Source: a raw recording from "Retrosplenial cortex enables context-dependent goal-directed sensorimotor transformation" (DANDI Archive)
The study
Thirsty head-fixed mice get water for licking within 1 s of a 3 ms whisker deflection, but only during one of two background noises; licking after a 10 ms tone is always rewarded. It asks how context changes cortical activity from sensation to movement.

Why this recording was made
One of many sessions, not chosen for its content. Some sessions aim a blue laser at one cortical site per trial to excite inhibitory neurons (VGAT-ChR2, inferred). Awake mouse PB189; widefield jRGECO1a dF/F of left dorsal cortex through the skull, brighter meaning more population calcium; no single cells. Anterior right, lateral up, midline at bottom; top right is outside the brain. Approximate positions (x%, y%): whisker S1 (36,42), S2 (34,26), tongue/jaw M1 (74,52), whisker M1/M2 (70,81), retrosplenial (43,90). Four 5 s trials are joined, with jumps at 5, 10 and 15 s; 0.1 s per frame; 27.8 µm pixels. Pink noise (whisker rewarded). Whisker at 1.0 s, laser (38,89), lick ~1.4 s; no stimulus at 6.0 s, laser off the left edge, no lick; whisker at 11.0 s, laser (38,17), lick ~11.4 s; tone at 16.0 s, laser (27,46), lick ~16.3 s. Each lick earned water; each laser lasted 1 s. Limits: 25th-percentile baseline; no blood or motion correction; brightness under the laser is artefact.

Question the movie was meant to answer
Does cortical brightness change around stimuli, laser and licking, where and when, and does it differ between trials?

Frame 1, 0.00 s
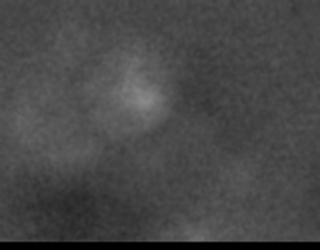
The left dorsal cortex of an awake, thirsty mouse is in ongoing spontaneous activity, a second before any stimulus. jRGECO1a reports calcium entering active neurons, summed over cell bodies, dendrites and axons, so each bright region is a population that has recently been active together. In mice generally, a whisker deflection reaches S1 through brainstem and thalamus, spreads within tens of milliseconds to S2 and whisker motor cortex, and, if the mouse responds, is followed by activity in tongue and jaw motor cortex. Here pink noise makes the whisker rewarded, and the laser should drive inhibitory neurons to silence one site. At 0.1 s per frame, the sequence from sensation to movement will be only partly resolved.

Now somatosensory cortex is the most active area: calcium is raised in a patch centred just anterior to the marked whisker S1 site, fading toward S2. Spontaneous whisking or other body movement could drive it, or internal fluctuation; the frame cannot separate these. Posteromedial cortex is lower, and the frontal midline shows a small rise, while tongue/jaw M1 shows no distinct focus. The evoked responses will therefore start from an uneven baseline, which blood flow may also shape.

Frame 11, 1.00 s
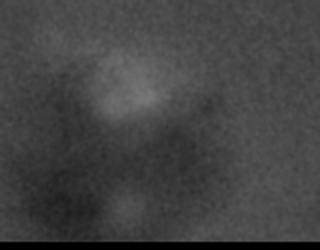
Before the whisker stimulus, somatosensory cortex passes through a short lull and then a second bout of spontaneous activity. The first S1 patch is gone within about 0.2 s, too fast for blood flow alone, so it was probably a brief population burst. A weaker focus posteromedial to S1 lasts until about 0.5 s. By 0.7-0.8 s calcium rises again anterior to whisker S1, so this bout cannot be evoked.

At 1.0 s the active area has extended posteriorly across whisker S1 and toward S2, while medial and posterior cortex has dropped. The spread could be the spontaneous bout travelling, driven perhaps by whisking, or the earliest whisker response; stimulus onset falls at this frame, so the two cannot be separated. The faint spot near the retrosplenial midline matches the laser target and is probably the light's artefact, not local activity. The simultaneous medial drop cannot yet be attributed to silencing. Tongue/jaw M1 shows no focus.

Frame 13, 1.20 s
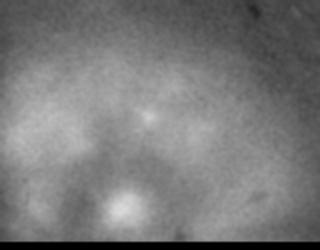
Within 0.2 s of the whisker deflection, calcium rises across most of dorsal cortex. At 1.1 s marked whisker S1 is slightly highest, but mainly because it was already active: it gains about 1.4% dF/F, less than whisker M1/M2 (2.2%) or posterolateral, probably visual, cortex (2.5%). A whisker response may be included, yet the rise does not single out S1, and 0.1 s sampling cannot order these areas; in a related task focal S1 and S2 responses came first (PMC8285666). By 1.2 s probable visual cortex is strongest, with a small focus anteromedial to whisker S1 and a broader one further anterior. Tongue/jaw M1 shares the rise without its own focus, before the lick at about 1.4 s.

So widespread a rise probably combines sensory spread with arousal or preparatory movement. The area outside the brain changes texture from 1.1 s, so movement had probably begun before the lick, and motion may add; the mouse may also see the laser.

Medial cortex around the laser spot rises less. Local inhibition could explain this, but posteromedial cortex was already low. The bright spot itself remains artefact.

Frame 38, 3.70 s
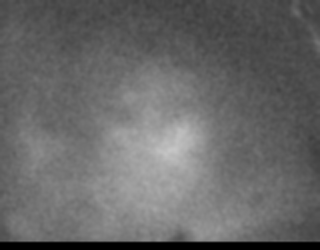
The broad response peaks at 1.3 s, just before the lick, and then narrows to anterolateral cortex. Whisker S1 falls from 5.5 to 2.1% dF/F by 1.6 s and probable visual cortex fades too, while activity holds near 5% in two foci, one beside marked tongue/jaw S1 and one between it and probable forelimb cortex; tongue/jaw M1 shares it. Licking and water probably sustain these orofacial populations; they weaken by 2.0 s.

Meanwhile a low-calcium arc deepens around the laser site, reaching toward whisker S1, and lifts within one frame of light offset. This timing strengthens the case for silencing by inhibitory neurons, although the artefact hides the target itself and blood absorption could add to the dip.

Probable hindlimb/trunk cortex, about 0.5 mm from the target, jumps from 1.4 to 4.9% at 2.1 s and stays high to 2.4 s with its forelimb extension. So abrupt a start favours rebound, which is known after such inhibition (PMC6892606). It does not explain the rest: activity dips at 2.7 s, recovers at 3.0 s, surges at 3.3 s as texture outside the brain changes, and recedes by 3.7 s to a more anterior focus. These later bouts better fit body movement or internal fluctuation.

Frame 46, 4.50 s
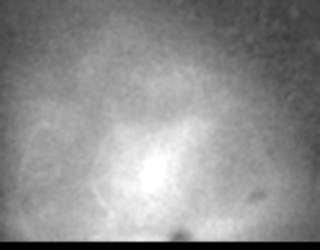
Limb and trunk somatosensory cortex enters its strongest bout so far, which then recruits most of dorsal cortex. At 3.8 s calcium is still highest in the anterior focus, probably forelimb cortex. By 4.0 s the peak shifts posteromedially, probably to hindlimb/trunk cortex, and it strengthens through 4.2 s while the forelimb part stays active. From 4.2 s the rise spreads to frontal midline, posterior and lateral cortex, with a weaker focus anterior to whisker S1 at 4.4 s. The hindlimb/trunk focus dips then, but surges again at 4.5 s.

No stimulus or laser is on, and more than two seconds have passed since the laser ended, so inhibitory rebound is unlikely. Body movement, with sensory feedback from the limbs plus arousal, probably drives both the focus and the spread. Sharper vessel-like edges and changed texture outside the brain from 4.2 s fit movement, but mean that uncorrected motion may add to the widespread rise.

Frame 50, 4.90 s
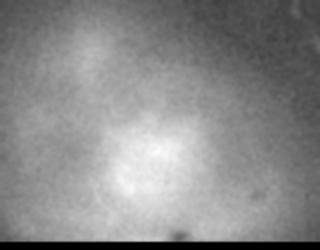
The limb and trunk bout peaks and then begins to shut down, while a second population becomes active laterally. Between 4.5 and 4.7 s the hindlimb/trunk focus expands anterolaterally into probable forelimb cortex, joining them into one saturated patch, so its true peak is hidden. The patch shrinks at 4.8 s, and by 4.9 s two weaker foci remain. Synchronous input has probably fallen, letting indicator calcium decay; the change is too fast to be mainly blood flow.

A separate focus just posterior to marked S2, between it and marked auditory cortex, is distinct by 4.7 s and persists as the medial patch fades. It could be S2 receiving body input, or auditory cortex responding to movement-generated sound; no tone is played. Posterolateral, probably visual, cortex rises modestly around 4.6-4.7 s and then weakens, and the frontal midline rise also fades. This regional sequence supports body movement with sensory feedback, though movement itself is not visible. Tongue/jaw M1 shows no distinct focus.

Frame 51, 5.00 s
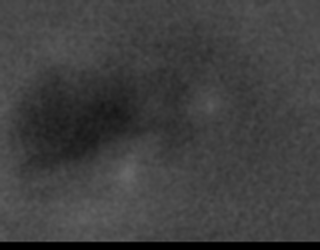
Cortex is now in a quieter state, but it did not get there in 0.1 s: the recording jumps to another trial here, so the end of the limb and trunk bout was not recorded. This is the baseline of the no-stimulus trial, a second before its laser.

Calcium is low across dorsal cortex and lowest in a band from marked whisker S1 into posterolateral, probably visual, cortex. These populations are probably firing less together, as when a mouse is still and not whisking, though behaviour is not visible; residual blood absorption could deepen the band. Neither laser nor stimulus can explain it, as both are off. Two weak foci remain, one in probable hindlimb/trunk cortex and one anterolateral, just posterior to tongue/jaw M1, perhaps small local bursts.

The first trial began with somatosensory cortex raised, so baseline state differs between trials, and later responses must be judged against their own starting level.

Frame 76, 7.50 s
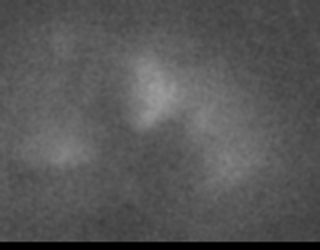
With no whisker stimulus or lick, a spontaneous bout is cut short when the laser comes on. Posterolateral, probably visual, cortex recovers from its low by 5.4 s, and by 5.8 s a focus beside marked tongue/jaw S1 is strongest.

The laser starts at 6.0 s, and within 0.1 s calcium in probable visual cortex falls from 1.5 to -1.5% dF/F. The low fluctuates but lasts through 6.8 s, at times reaching whisker S1 and medial cortex, and is gone by 7.1 s, just after light offset. Hindlimb/trunk cortex rises medially at 6.8 s. Silencing by inhibitory neurons is the likelier cause: this site lowered visual cortex in seven of eight trials checked from this and another mouse, but not in a calcium-insensitive mouse. The low's centre about 0.5 mm inside the field is no objection, because such inhibition spreads about 1 mm beyond the light (PMC6892606). A spontaneous lull may deepen it, as this cortex was low at 5.0 s without laser.

By 7.3-7.5 s, somatosensory cortex anterior to whisker S1 is active together with a frontal band toward whisker M1/M2, plus a posterior focus. S1 and motor cortex excite each other in mice, so whisking or facial movement is plausible; rebound may contribute posteriorly.

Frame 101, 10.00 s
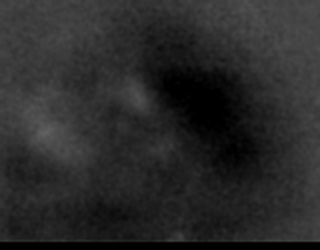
Without stimulus, lick or laser, activity alternates between somatosensory and visual cortex. Somatosensory cortex anterior to whisker S1 stays raised through 8.3 s, while probable visual cortex dips between 7.8 and 8.1 s, nearly a second after the laser ended. This lull shows that visual cortex fluctuates by itself, but it is shallower and far smaller than the low during the light, so it does little to weaken silencing as the cause of that one. By 8.8 s visual cortex surges, cortex just anterior to whisker S1 falls, and a second focus lies beside marked tongue/jaw S1. Anterior cortex is low at 9.1-9.2 s and only weak scattered foci remain at 9.6 s, so shifting arousal or behaviour probably engages these areas in turn.

At 10.0 s the recording jumps to another trial, so the deep low between whisker S1 and tongue/jaw M1, centred near tongue/jaw S1 and reaching medially, did not develop from that state. Orofacial sensorimotor populations may be quiet while the mouse withholds licking, or blood absorption after unseen earlier activity may contribute. The low is clipped, hiding its depth, and precedes this trial's whisker stimulus and laser.

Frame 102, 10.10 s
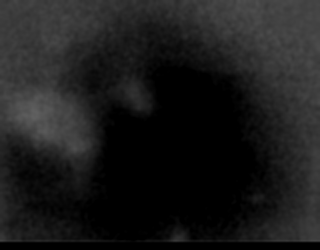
Most of sensorimotor cortex falls quiet together within 0.1 s. The low that lay between whisker S1 and tongue/jaw M1 now takes in tongue/jaw M1, probable limb/trunk cortex, whisker M1/M2 and most of the midline toward retrosplenial cortex, leaving about a quarter of the field at the display floor. Posterolateral, probably visual, cortex escapes the fall, and a small focus just anterior to whisker S1 drops too but stays above the floor.

Such a fast, wide drop suggests shared excitatory input was withdrawn, perhaps as an active state or movement ended, leaving indicator calcium to decay. Much of this cortex was already near the display floor, so clipping exaggerates the fall and hides its depth. Blood absorption usually builds more slowly, so it is unlikely to drive this step; uncorrected motion could add to it. Laser and whisker stimulus are still 0.9 s away, so neither silencing nor sensation explains it.

The breadth weakens my earlier idea of a specifically orofacial quieting tied to withheld licking.

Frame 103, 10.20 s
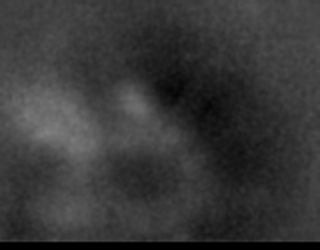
Most of the silent cortex climbs back toward baseline within 0.1 s, starting from its posterior and medial side. Calcium rises off the display floor across probable forelimb and parietal cortex, retrosplenial cortex and, more weakly, whisker M1/M2, although forelimb and frontal cortex stay about 1% dF/F below baseline. The focus just anterior to whisker S1 strengthens and extends anteromedially as a band, perhaps as barrel and neighbouring limb cortex share excitatory input. Probable visual cortex, now rising to about 2%, is the most active region. Probable hindlimb/trunk cortex lags as an island of low calcium, and the strip from anterior to whisker S1 into tongue/jaw M1 remains lowest.

So my reading of the 10.1 s drop as an active state ending now looks wrong: it lasted about one frame. It may have been a brief shared pause in firing, but a dip this short is fast for jRGECO1a, so motion may have contributed. The area outside the brain barely changed, arguing against a uniform light fluctuation. The orofacial low outlasts the wider dip, so local quieting there regains some support. Stimulus and laser are still to come.

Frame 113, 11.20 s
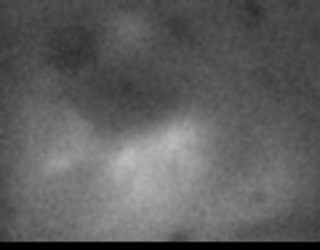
Before the whisker deflection, sensorimotor cortex alternates between short bouts and lulls. Calcium rises just lateral to marked tongue/jaw S1 at 10.4 s, and anterior to whisker S1 by 10.7 s, where it had been low 0.2 s earlier. By 11.0 s cortex around tongue/jaw S1 and M1 is again near the display floor, while probable visual cortex weakens. This recurrence argues against the orofacial low being sustained quieting, as I had suggested.

By 11.2 s, 0.2 s after the deflection, calcium rises across medial cortex, strongest in probable limb/trunk cortex. Whisker M1/M2 and tongue/jaw M1 share the rise without clear foci, before the lick. Whisker S1 and cortex around S2 stay low, with a sharp border, and the spot near S2 is probably laser artefact. Trial one's spared side was medial, near its laser, so local inhibition probably blunts the lateral response here. Activity outside the silenced zone probably reflects arousal or movement preparation, perhaps with remaining sensory input; motion could add.

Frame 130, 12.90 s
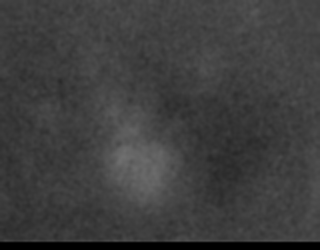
Whisker S1 and neighbouring posterolateral cortex stay suppressed through the laser, while the licking mouse engages cortex outside that zone. The low is deepest at about 11.6 s, begins to lift at 12.0 s and has gone from whisker S1 by 12.2 s; tracking the light this closely, it strengthens the case for silencing by inhibitory neurons, though blood may deepen it. The lick at about 11.4 s shows that strong S1 activity was probably not needed then, but an early response could have escaped.

A band from probable hindlimb/trunk through forelimb cortex toward tongue/jaw S1 is already active at 11.3 s, before the lick, so it includes preparation or movement already under way. It weakens by 11.6-11.7 s and strengthens again to 12.1 s, when tongue/jaw S1 reaches 4.0% dF/F, probably with continued licking or drinking.

At 12.3 s hindlimb/trunk cortex surges to about 8%, with a forelimb extension, then decays to a weak focus by 12.9 s as cortex toward whisker M1/M2 falls low. It climbs just after light offset, so rebound is possible, but it was raised throughout the light, lies mostly medial to the silenced zone and resembles the laser-free 4.5 s bout. Sharp lines outside the brain, strongest at 11.9-12.2 s, favour movement.

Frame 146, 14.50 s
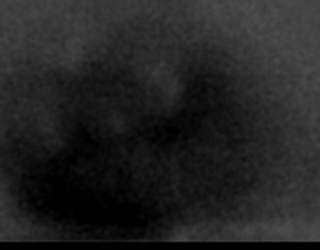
Cortex moves through alternating lulls and bouts more than a second after the laser, ending in a broad quiet state. By 13.2 s the hindlimb/trunk bout is gone, and probable forelimb and adjoining frontal cortex falls low. The low deepens by 13.4 s and lifts by 14.0 s, so blood following the earlier lick and movement could contribute. Retrosplenial and medial visual cortex also dips at 13.2 s but recovers within 0.2-0.3 s, which is too quick for blood alone.

Probable visual cortex and a focus just anterior to whisker S1 then become active together by 14.0 s, perhaps through whisking and arousal. They do not collapse together: the S1 focus falls with frontal and limb cortex at 14.3 s, while probable visual cortex holds until 14.4 s and drops only at 14.5 s. The low is then deepest in retrosplenial and medial visual cortex, where clipping hides its depth. Excitatory drive was probably withdrawn region by region rather than in one step. The area outside the brain stays steady, arguing against a uniform light change.

A frontal orofacial/forelimb low recurring after a rewarded lick further weakens my link to withheld licking.

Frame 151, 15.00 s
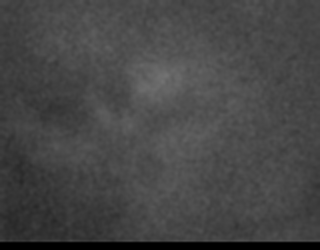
Cortex leaves its broad quiet state region by region. Retrosplenial and medial visual cortex recover first, rising from the display floor by 14.6 s, while probable forelimb cortex lifts more slowly. Posterolateral, probably visual, cortex is still below baseline when at 14.8 s it drops abruptly to the floor with a sharp anterior border; it partly recovers by 14.9 s. A brief loss of excitatory drive to visual areas could cause this, but so fast a fall is surprising for jRGECO1a; clipping hides its depth, and motion may add. Blood is too slow. The laser has been off for nearly 3 s, so visual cortex can fall this far without light; a single low is therefore not evidence of silencing unless its start and end follow the laser, as they did between 6.1 and 7.0 s.

At 15.0 s the recording jumps to the tone trial, so visual cortex's full recovery was not recorded. This trial starts from a more even baseline, with a mild focus anterior to whisker S1, probably spontaneous, and lower posteromedial cortex. Tongue/jaw M1 shows no focus, a second before the tone.

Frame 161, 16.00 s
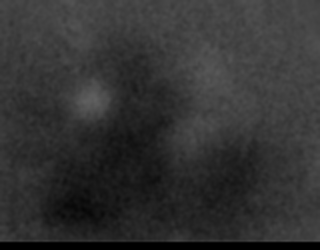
Before the tone, a spontaneous bout passes through sensorimotor and visual cortex and then collapses. By 15.3 s the focus anterior to whisker S1 strengthens, and activity appears around marked tongue/jaw S1, posterior to tongue/jaw M1. Both persist at 15.5 s, with the first closer to whisker S1. Probable visual cortex joins strongly by 15.7 s, while probable limb/trunk cortex falls low. Whisker S1 fades by 15.8-15.9 s, leaving visual and anterolateral foci. Whisking, facial movement and arousal could engage these areas in turn.

By 16.0 s calcium is low from around whisker S1 through retrosplenial cortex and near whisker M1/M2; only weak anterolateral activity remains. The isolated spot posterior to S1 is laser artefact. Silencing could contribute near it, but the low reaches distant medial and frontal cortex and had begun medially before the light, so lost shared drive is also likely. Such speed is surprising for jRGECO1a, though steady signal outside the brain argues against uniform dimming. Tone and laser begin at this frame, so no auditory response can yet be identified.

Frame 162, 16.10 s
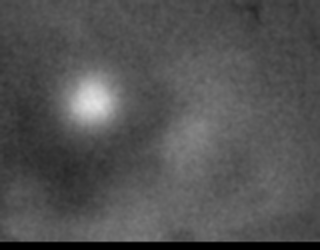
Within 0.1 s of the tone, calcium rises across medial and frontal cortex, before the lick at about 16.3 s. Probable forelimb cortex forms the clearest focus, and retrosplenial cortex and the frontal midline recover with whisker M1/M2. Tongue/jaw M1 shares the rise without its own focus, and no separate focus marks probable auditory cortex posterolateral to S2. Tone-evoked arousal or movement preparation could drive so broad a rise, as after the whisker in trials one and three, but spontaneous rebound from the 16.0 s low is also possible. A new sharp dark mark outside the brain suggests motion could add.

Cortex posteromedial to the laser and toward whisker S1 recovers least. Local inhibition probably contributes, as in those trials, although this cortex started low. The enlarged bright spot is artefact and hides the target.

The quick recovery of distant cortex makes silencing an unlikely cause of its 16.0 s low and fits a brief shared pause better.

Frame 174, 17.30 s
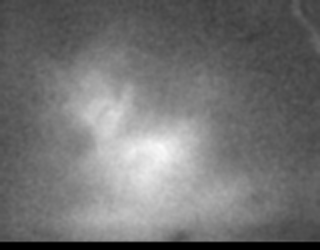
During the laser, cortex around its target is suppressed while the licking mouse engages anterior cortex; afterwards limb/trunk cortex surges. A low-calcium ring deepens from 16.3 to 16.5 s. Its posteromedial extension lifts by 16.7 s, so that part was probably a separate lull, whereas the ring itself persists through 17.0 s and clears by 17.1-17.2 s. This timing again fits local inhibition, though blood absorption may add.

Probable forelimb cortex and cortex around tongue/jaw S1 reach their first peak at 16.2 s, just before the lick, and tongue/jaw S1 then holds a steady level through 16.9 s while forelimb cortex dips and recovers. Preparation probably starts this activity and licking or drinking sustains it.

A hindlimb/trunk focus appears by 16.8-16.9 s, before the laser ends, so rebound probably did not start it. By 17.3 s it has surged and spread anteriorly and medially, resembling the laser-free 4.5 s bout; a shifting line outside the brain suggests movement. The steep climb follows light offset, so rebound elsewhere may still add. A second patch now occupies the former target. Its irregular shape suggests real activity, with rebound a plausible contributor, though motion may add.

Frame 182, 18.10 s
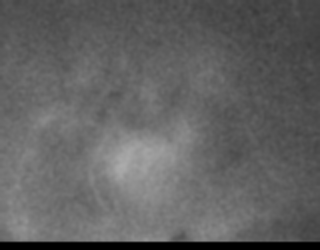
Limb and trunk somatosensory cortex peaks at 17.4 s and then declines, while the wider recruitment ends sooner. At the peak the hindlimb/trunk and forelimb foci saturate, hiding their true maximum, and medial, frontal and lateral cortex share the rise. Calcium falls sharply almost everywhere by 17.6 s, then more slowly in limb cortex, where the strongest point moves from the forelimb side to posterior hindlimb/trunk cortex by 18.0 s; at 18.1 s it is still near 4% dF/F. Synchronous drive has probably dropped, leaving weaker limb feedback and indicator decay. The line outside the brain fades by 17.7 s as the bout weakens, which fits movement ending.

The patch at the former laser target fades into its surroundings by 17.7 s. Brief rebound remains possible, but the patch peaked together with limb cortex, favouring shared movement-related drive; a vessel-like streak beside it means motion may contribute. By 18.1 s whisker S1 has fallen back from about 6 to 1.5%, and probable visual cortex, near 2.7%, keeps only weak foci.

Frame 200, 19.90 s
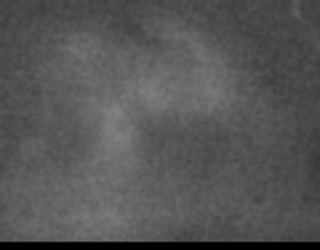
Limb cortex continues to decline through 18.4 s, while probable visual and lateral cortex, including tongue/jaw S1, hold or gain slightly, by less than 1% dF/F, so activity becomes more even rather than surging again. This shared state ends by 18.7 s. From 18.8 to 19.0 s calcium falls below baseline in probable lateral visual cortex, to about -1.5%, and less deeply in medial visual/retrosplenial cortex, with a less affected strip between them.

Both lows lift substantially by 19.2-19.3 s, so a lull in shared visual drive is more likely than slow blood absorption alone. The laser ended two seconds before, making direct silencing unlikely. A vessel-like line outlasts the limb bout, so blood-volume change or motion may contribute.

Meanwhile two foci, anterior to whisker S1 and beside marked tongue/jaw S1, become prominent. By 19.9 s cortex just medial to marked whisker S1 has joined them, while limb cortex stays lower. Activity has thus passed from limb to probable whisker and orofacial populations without any stimulus or reported lick, perhaps through whisking or facial movement. Tongue/jaw M1 itself shows no separate focus.

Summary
In this awake mouse, jRGECO1a shows the left dorsal cortex as linked populations that are never at rest: somatosensory, visual and limb areas take turns in bouts lasting tenths of a second to about a second. Stimuli, laser and licks act on this moving background. Calcium rose widely after the whisker deflections (1.1-1.3 s, 11.1-11.3 s) and the tone (16.1-16.2 s), before each lick. Around and after the licks, activity was held or renewed in anterolateral cortex near tongue/jaw S1 rather than clearly within tongue/jaw M1 (1.3-1.9, 11.3-12.1, 16.2-16.9 s), probably reflecting orofacial sensation and movement. During all four laser periods, cortex near the light stayed low and recovered near light offset, as expected if inhibitory neurons silence it. Limb and trunk cortex later surged in the licking trials (2.1-2.4 and 4.5-4.7, 12.3, 17.4 s), probably with body movement, and perhaps with rebound at 2.1 s. Without stimulus or lick (5-10 s), spontaneous bouts and lulls continued outside the laser. The last trial ended with activity around whisker S1 and tongue/jaw S1 (19.9 s).

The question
Partly. Cortical calcium changes around stimuli (1.1-1.3, 11.1-11.3, 16.1-16.2 s), laser (1.6-2.0, 6.1-6.8, 11.2-12.0, 16.3-17.0 s) and licking (1.3-1.9, 11.3-12.1, 16.2-16.9 s). Trials differ: the low follows the laser, medial in trial one, posterior and at times wider in trial two, lateral in trial three and posterolateral in trial four. The edge-targeted laser also silenced: visual cortex fell within 0.1 s of light onset and recovered by 7.1 s, and the same site lowered it in seven of eight trials checked from this and another mouse but not in a calcium-insensitive one. Visual cortex can fall as low without light (14.8 s), so timing and repetition carry this conclusion. Other causes remain uncertain: baselines differ, bouts occur spontaneously (0.8, 15.7 s), each stimulus and laser-site combination appears once, and blood flow and motion are uncorrected. Whisker S1's response cannot be isolated, because it was already active at 1.0 s and lay in the silenced zone at 11.0 s. Sampling at 0.1 s cannot order sensory and motor areas, and context cannot be tested because only pink noise appears.

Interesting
1. Limb and trunk cortex surged in all three licking trials, about 1-3 s after the lick, but not comparably in this recording's no-lick trial. Postural or limb movement is the likeliest cause. Each of the three trials also climbs near laser offset, so rebound may add, most plausibly at 2.1 s beside the target. Neither laser nor water is required, because the same mouse showed a comparable surge around an unrewarded lick without laser; smaller surges in no-lick trials of other recordings show that licking is not required either. Moderately sure. Test with limb video and laser-off trials, aligned to lick, reward and movement.

2. Foci anterior to whisker S1 and at tongue/jaw S1 recur together (5.6-5.8, 7.3, 15.3-15.5, 19.3-19.9 s), often while limb cortex is lower. Outside the laser all areas mostly rise and fall together; once the global signal is removed, these two correlate weakly (about 0.2) and each is weakly opposed to limb cortex (about -0.3), which that removal itself can create. Alternating networks are possible, with low to moderate confidence. Test with seed correlations across many trials, regressing out whisker and jaw movement.

3. Broad cortex dropped and largely recovered within about 0.1-0.2 s without, or just at, laser onset (10.1, 16.0 s). Local steps between frames were three to five times larger here than in a calcium-insensitive recording, which favours a neural contribution, but they are fast for jRGECO1a, so confidence in brief shared pauses of firing is low. Test with electrophysiology, faster imaging and a calcium-insensitive control channel in the same mouse.

